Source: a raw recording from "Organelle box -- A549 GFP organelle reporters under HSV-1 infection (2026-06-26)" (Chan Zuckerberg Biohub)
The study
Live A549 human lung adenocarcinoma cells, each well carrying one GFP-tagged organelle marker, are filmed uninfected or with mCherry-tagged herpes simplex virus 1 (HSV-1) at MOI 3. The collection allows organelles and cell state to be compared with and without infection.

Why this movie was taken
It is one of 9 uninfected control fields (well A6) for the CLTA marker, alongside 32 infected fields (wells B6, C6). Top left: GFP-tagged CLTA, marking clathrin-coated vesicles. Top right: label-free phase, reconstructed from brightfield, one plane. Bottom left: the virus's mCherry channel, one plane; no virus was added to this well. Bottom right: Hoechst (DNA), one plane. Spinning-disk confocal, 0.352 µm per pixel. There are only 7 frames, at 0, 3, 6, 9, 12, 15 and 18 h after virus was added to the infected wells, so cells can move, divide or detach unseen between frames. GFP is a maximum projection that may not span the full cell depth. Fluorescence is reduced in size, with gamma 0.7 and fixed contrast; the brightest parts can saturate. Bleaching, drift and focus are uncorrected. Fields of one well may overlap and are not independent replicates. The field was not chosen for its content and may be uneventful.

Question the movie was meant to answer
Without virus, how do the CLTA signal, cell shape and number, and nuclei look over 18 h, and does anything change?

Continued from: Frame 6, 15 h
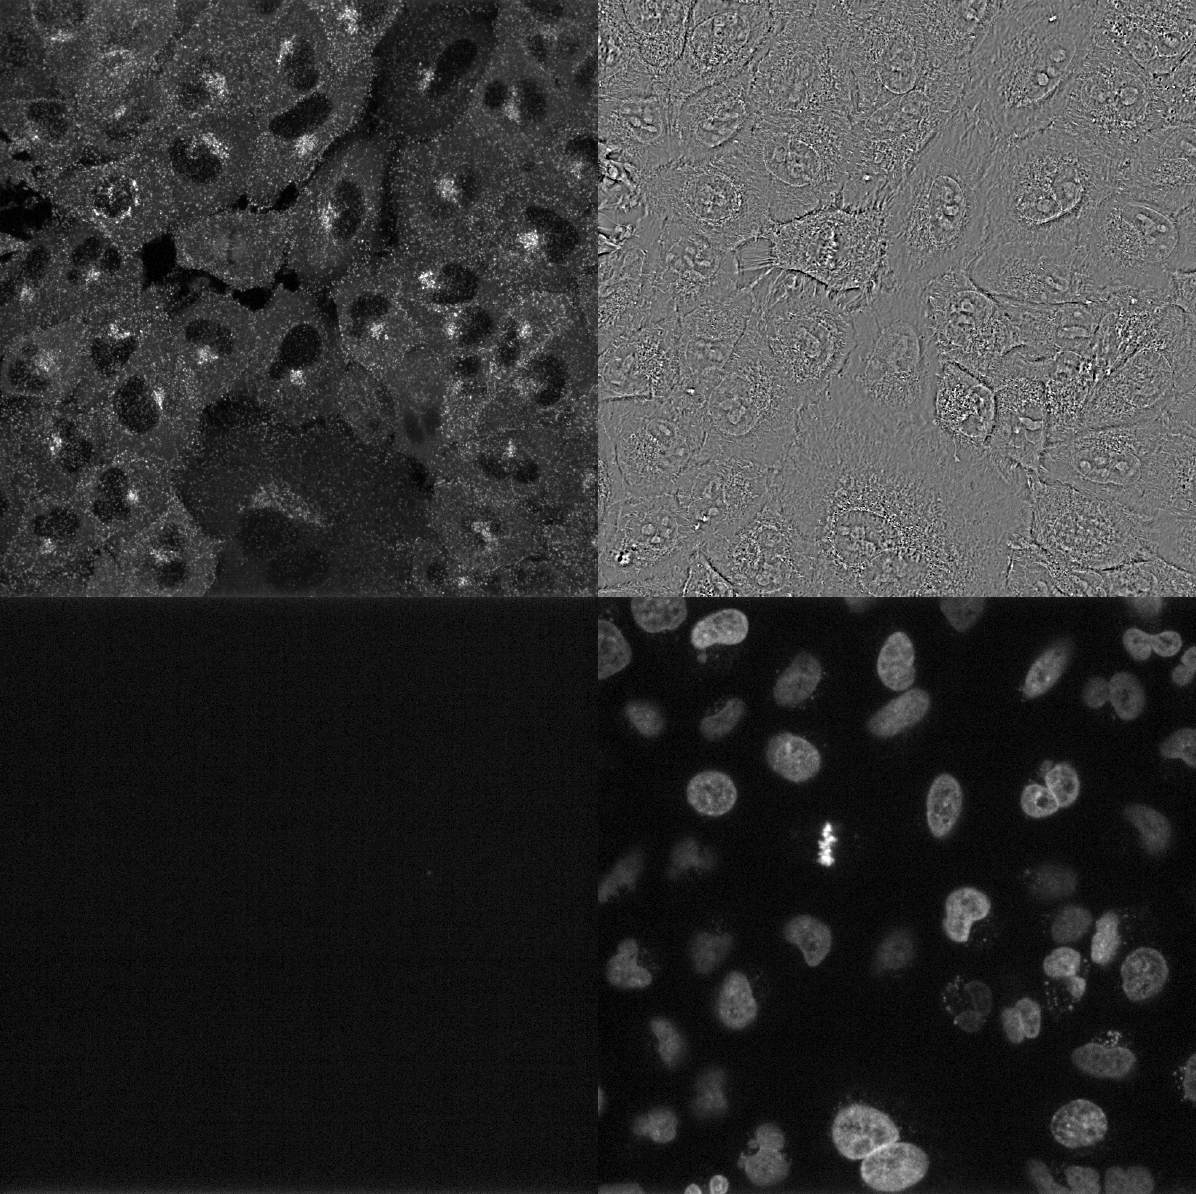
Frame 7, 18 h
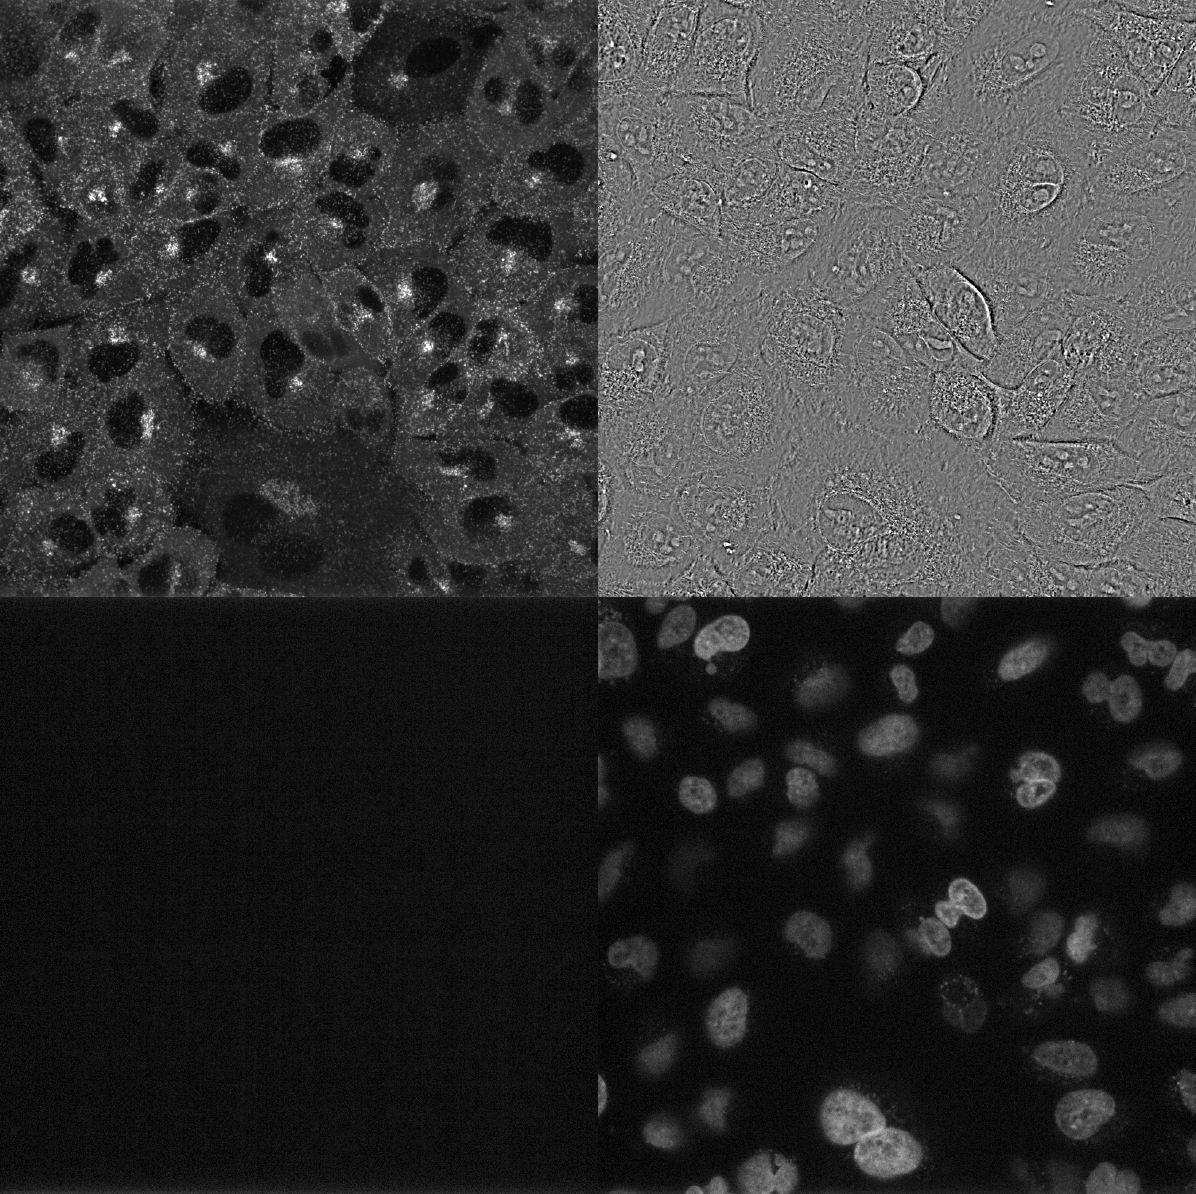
The sheet has sealed and grown denser, mainly through division and spreading. The central metaphase cell is gone; flat cells with small interphase nuclei and compact CLTA clusters occupy its place, so it almost certainly finished dividing. Where the cell with the ring-shaped CLTA cluster lay, two smaller nuclei now sit side by side, supporting the suggestion that it was preparing to divide. Two more single large nuclei, one next to it and one near the top edge, have likewise apparently given way to smaller pairs, though these mitoses passed unseen. The slits left by rounding have closed, probably as daughters respread.

A raised, elongated cell with a lobed nucleus now crowds a neighbour near the granular cell, which persists with a pale nucleus and Hoechst specks. The binucleate cell remains undivided.

Puncta and juxtanuclear clusters persist, and mCherry is absent. Without virus, then, cell number, contacts and mitotic clathrin change, while interphase clathrin organization shows no sustained loss.

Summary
A549 epithelial cells spread, divide and seal a sheet while keeping their clathrin coats. CLTA marks puncta, probably plasma-membrane pits and endosomal coats, and a juxtanuclear cluster where Golgi and recycling membranes normally gather. At 0 h the cells bordered wide gaps, about 23% of the field in phase. Spreading and crawling, including by a very large binucleate cell, cut this to about 11% at 3 h, 4% at 6 h and under 1% at 9 h, with few added nuclei; most of the rise in number came after 9 h. Metaphase plates appeared in one cell at 0 h, two at 12 h and one at 15 h, and a third cell looked prophase-like at 12 h. In each case, later frames showed flat cells with small interphase nuclei at or near the site, although not every daughter could be paired. Metaphase cells lost their CLTA cluster, and neighbouring interphase cells did not, so the change follows the cell cycle. Rounding reopened a little bare space at 12 and 15 h, and respreading closed it by 18 h. By then the sheet was sealed and denser, with smaller nuclei in many cells, as expected after recent divisions and crowding.

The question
The movie answers it clearly for general appearance, partly for amounts. Without virus, interphase CLTA kept its puncta and juxtanuclear clusters from 0 to 18 h. The fading at thin margins at 3 and 12 h came with sparser puncta over nuclei and reversed by 6 and 15 h; two other control fields of this well showed no such dips, so a focal plane missing the basal surface probably explains it. Cell shape and number did change: the gaps sealed, as they nearly or fully did in those two fields, and nuclei in this field rose from roughly 35 to 60 through division and possibly immigration. Lobed and paired nuclei existed from the start. No infection signal appeared, only a lone mCherry speck at 15 h. Three-hour intervals, focus changes and a single well prevent division rates, fates or CLTA levels from being measured.

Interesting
1. One cell's CLTA cluster opened into a ring around a round, enlarged nucleus at 15 h, and two smaller nuclei lay there at 18 h. Another had a broad CLTA arc around a granular nucleus without visible nucleoli at 12 h, and smaller nuclei had replaced it at 15 h. Golgi unlinking, which in other cells occurs in G2 and is needed for mitotic entry [PMC9263219], could explain this. Confidence is moderate, because both mitoses passed unseen and CLTA is not a Golgi-specific marker. Imaging every 5 minutes with a Golgi marker and a FUCCI cell-cycle reporter would test it.

2. The very large binucleate cell kept dim CLTA and two touching nuclei that turned together, without dividing. It may be arrested after failed cytokinesis, with clathrin diluted by volume or less expressed; a few ordinary-sized cells are also dim. Its persistence is clear; the cause is a guess. DNA content, p21 staining, and CLTA measured against cell volume could separate these.

3. A granular cell first seen at 9 h kept a pale nucleus, with Hoechst specks ringing a space beside it at 18 h. This could be dye in lysosomes, cytoplasmic DNA or slow decline, perhaps from Hoechst and light. Confidence is low. LysoTracker, a caspase reporter and an undyed control would discriminate.

